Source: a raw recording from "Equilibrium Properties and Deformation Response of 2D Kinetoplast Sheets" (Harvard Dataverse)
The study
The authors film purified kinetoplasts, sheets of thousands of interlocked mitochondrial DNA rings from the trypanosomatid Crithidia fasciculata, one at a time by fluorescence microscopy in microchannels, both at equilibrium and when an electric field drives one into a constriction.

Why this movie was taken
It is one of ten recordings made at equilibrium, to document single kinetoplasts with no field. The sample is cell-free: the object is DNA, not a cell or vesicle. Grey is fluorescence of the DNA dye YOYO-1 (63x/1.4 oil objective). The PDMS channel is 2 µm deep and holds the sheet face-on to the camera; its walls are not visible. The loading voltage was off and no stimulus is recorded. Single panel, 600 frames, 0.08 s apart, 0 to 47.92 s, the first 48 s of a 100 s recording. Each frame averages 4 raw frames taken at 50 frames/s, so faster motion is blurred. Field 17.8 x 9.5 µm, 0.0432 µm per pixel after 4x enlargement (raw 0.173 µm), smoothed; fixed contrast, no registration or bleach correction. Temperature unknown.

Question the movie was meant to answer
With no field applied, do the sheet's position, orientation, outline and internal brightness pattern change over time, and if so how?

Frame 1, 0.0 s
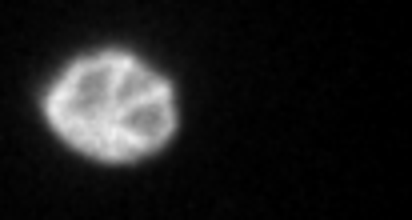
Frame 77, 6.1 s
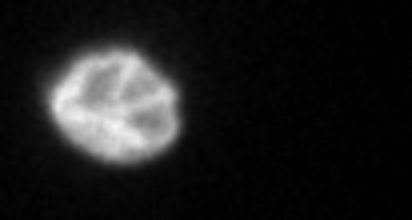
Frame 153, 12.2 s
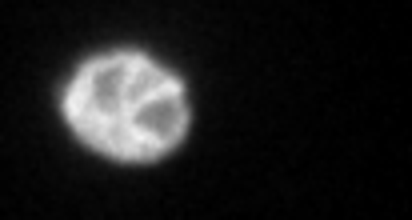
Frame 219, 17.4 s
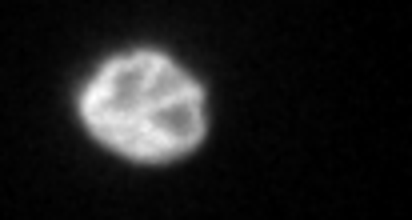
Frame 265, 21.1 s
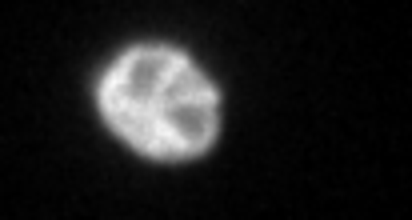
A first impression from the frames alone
Two widely separated time scales: a ridge skeleton that outlives the movie, on which fold contrast flickers within about a second. Seen: the same spoke-like ridges and three dim patches are recognisable from 0.0 to 47.8 s, while individual ridges fade and recover, mostly within about a second. Known: rings cannot relink without a topoisomerase, and free kinetoplasts buckle into a cap. Inference: a uniform thermal membrane would lose all its fold positions at a similar rate, so something fixed must choose the fold lines. Candidates are uneven linkage, maxicircles at the rim, or built-in curvature flattened by the shallow channel into a few stress-focusing ridges. The skeleton would then act as a map of quenched structure in one network, or as one of several metastable ways to flatten a cap.

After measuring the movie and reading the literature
DNA chainmail keeps its wrinkles while quivering slightly
One sheet of interlocked DNA rings kept the same pattern of bright wrinkles for all 48 seconds filmed, while the wrinkles quivered by roughly a tenth in contrast within about a second and never vanished; of three other sheets, one was as steady and two changed slowly.

First, what could not be tested. No movie releases and reconfines the same sheet, so the cause of the ridge pattern is open. Non-rigid alignment was not run, and there was no rigid object to measure alignment jitter. 'Outlives the movie' means longer than 48 s; the second half of the recording was not available.

A kinetoplast is a chainmail of DNA rings whose links cannot change without a topoisomerase (established knowledge). In M35, with translation and rotation removed, the interior pattern loses little correlation (0.96 to about 0.92) in the first two seconds and is then flat to 46 s. 2-s averages 46 s apart correlate at 0.987. Alignment by outline gives the same plateau, though its search started from the texture solution. Decay without a plateau, the first reader's refuting result, was looked for and not found. Residuals fade over about half a second and are gone by 5 s. They are small: three of three ridges vary in contrast by SD 0.03-0.04 about 0.26-0.33, and none disappears in 600 frames.

Several measurements limit this. About half the residual variance is gone by one frame. Lower-ridge contrast is mostly uncorrelated between frames, and upper and right ridges are anticorrelated, so noise and jitter contribute. Averaging four raw frames hides faster motion and lowers its amplitude; smoothing and enlargement make the 0.06 um jitter sub-pixel. Averaging could not create a 48-s plateau. Projection means a bright line may be a fold, tilted sheet or denser DNA.

Among four equilibrium sheets, all flicker on a similar scale, two (M35, M39) have a full plateau, and two (M12, M15) change over tens of seconds. Inner spokes are visible in two, M35 and M15, so stable inner spokes are seen in one sheet. Rotated copies correlate up to 0.63-0.77 in the other three, so object-specific interior pattern is secure by that test only in M35.

The inference that something quenched must choose the fold lines is not required: a permanently linked elastic sheet keeps a mean shape without it. Slow change in two of four mildly favours metastable folding, but unremoved bending or tilt could explain it.

The nearest paper I opened, PMC12604670, reports bounded, subdiffusive motion of tagged sites and treats the network as elastic. What is left is a small measurement of inner-pattern persistence in four slit-confined sheets. The source paper could not be opened; I recall, unverified, that its abstract already states a unique shape with sub-second fluctuations. The result is solid for M35 and largely expected.

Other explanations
1. Quenched structure (uneven linking, rim maxicircles) selects the ridge lines. For: stable pattern; rim maxicircles promote buckling in simulation (PMC12604670). Against: an elastic sheet in one folded state plateaus without it; slow change in 2 of 4. Likelihood of a dominant role 0.3; compatible with the main explanation.
2. Metastable folding on confinement. For: slow change in M12 and M15. Against: no discrete switch in any of 4; M12's block-like matrix was gradual at 1-s spacing. Likelihood 0.4; compatible. Needs release and reconfinement.
3. Static differences in DNA or dye density. For: same persistence. Against: patterns change slowly in 2 of 4, which tilt could also cause. Likelihood 0.15.
4. Flicker is only noise and registration jitter. For: half the variance gone by one frame; anticorrelated ridges; no rigid object filmed to measure jitter. Against: contrast of upper and right ridges stays correlated over several frames, unlike white noise. Likelihood 0.1.
5. Persistence forced by texture alignment or a fixed optical pattern. Against: the outline-only control, drift and co-rotation. Likelihood below 0.03.

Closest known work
Nearest opened: PMC12604670. Tagged maxicircle sites on C. fasciculata kDNA move subdiffusively about the network centre, with a plateau beyond 10 s, and the network is treated as tethered and elastic; rim maxicircles buckle it in simulation. Same: bounded motion in a permanent network. Differs: point tags, 70% glycerol, no slit, no fold pattern. Left as new: the persistence and flicker time of the inner pattern of untagged sheets in a slit, n=4.
PMC6955370 (not openable): as recalled, fixed unique shape and sub-second fluctuation in these same data.
PMC7810991 (opened): AFM of cup-like networks folded flat on mica; not dynamics in solution.
PMC8772382 and PMC11008367 (opened): simulations of a few linked rings in confinement.
Soh and Doyle 2021 (slit confinement) and He et al. 2023 (network structure) were seen only in a reference list; not read, and may overlap.

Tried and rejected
Texture-forced persistence: opposed by outline-only registration, which started from the texture solution. Fixed optical or wall pattern: rejected by drift and co-rotation. Duplicate frames and saturation: rejected; fluorescence loss: rejected. Ridges vanishing: rejected, tracked minimum 0.16. One sharp switch in M12: not supported. Single exponential: a stretched decay fits better in 3 of 4, the exponential better in M39.
Object-specific pattern in every sheet: not secure. The highest rotated-copy correlation is 0.50 in M35 but 0.77 in M39, 0.76 in M12 and 0.63 in M15. M12's frame correlation at 46 s (0.70) is below its own, though its first-to-last 5 s value is 0.81.
Not run: non-rigid registration, jitter from a rigid object, noise simulation, the second half of the 100 s recordings, six other sheets, release and reconfinement.

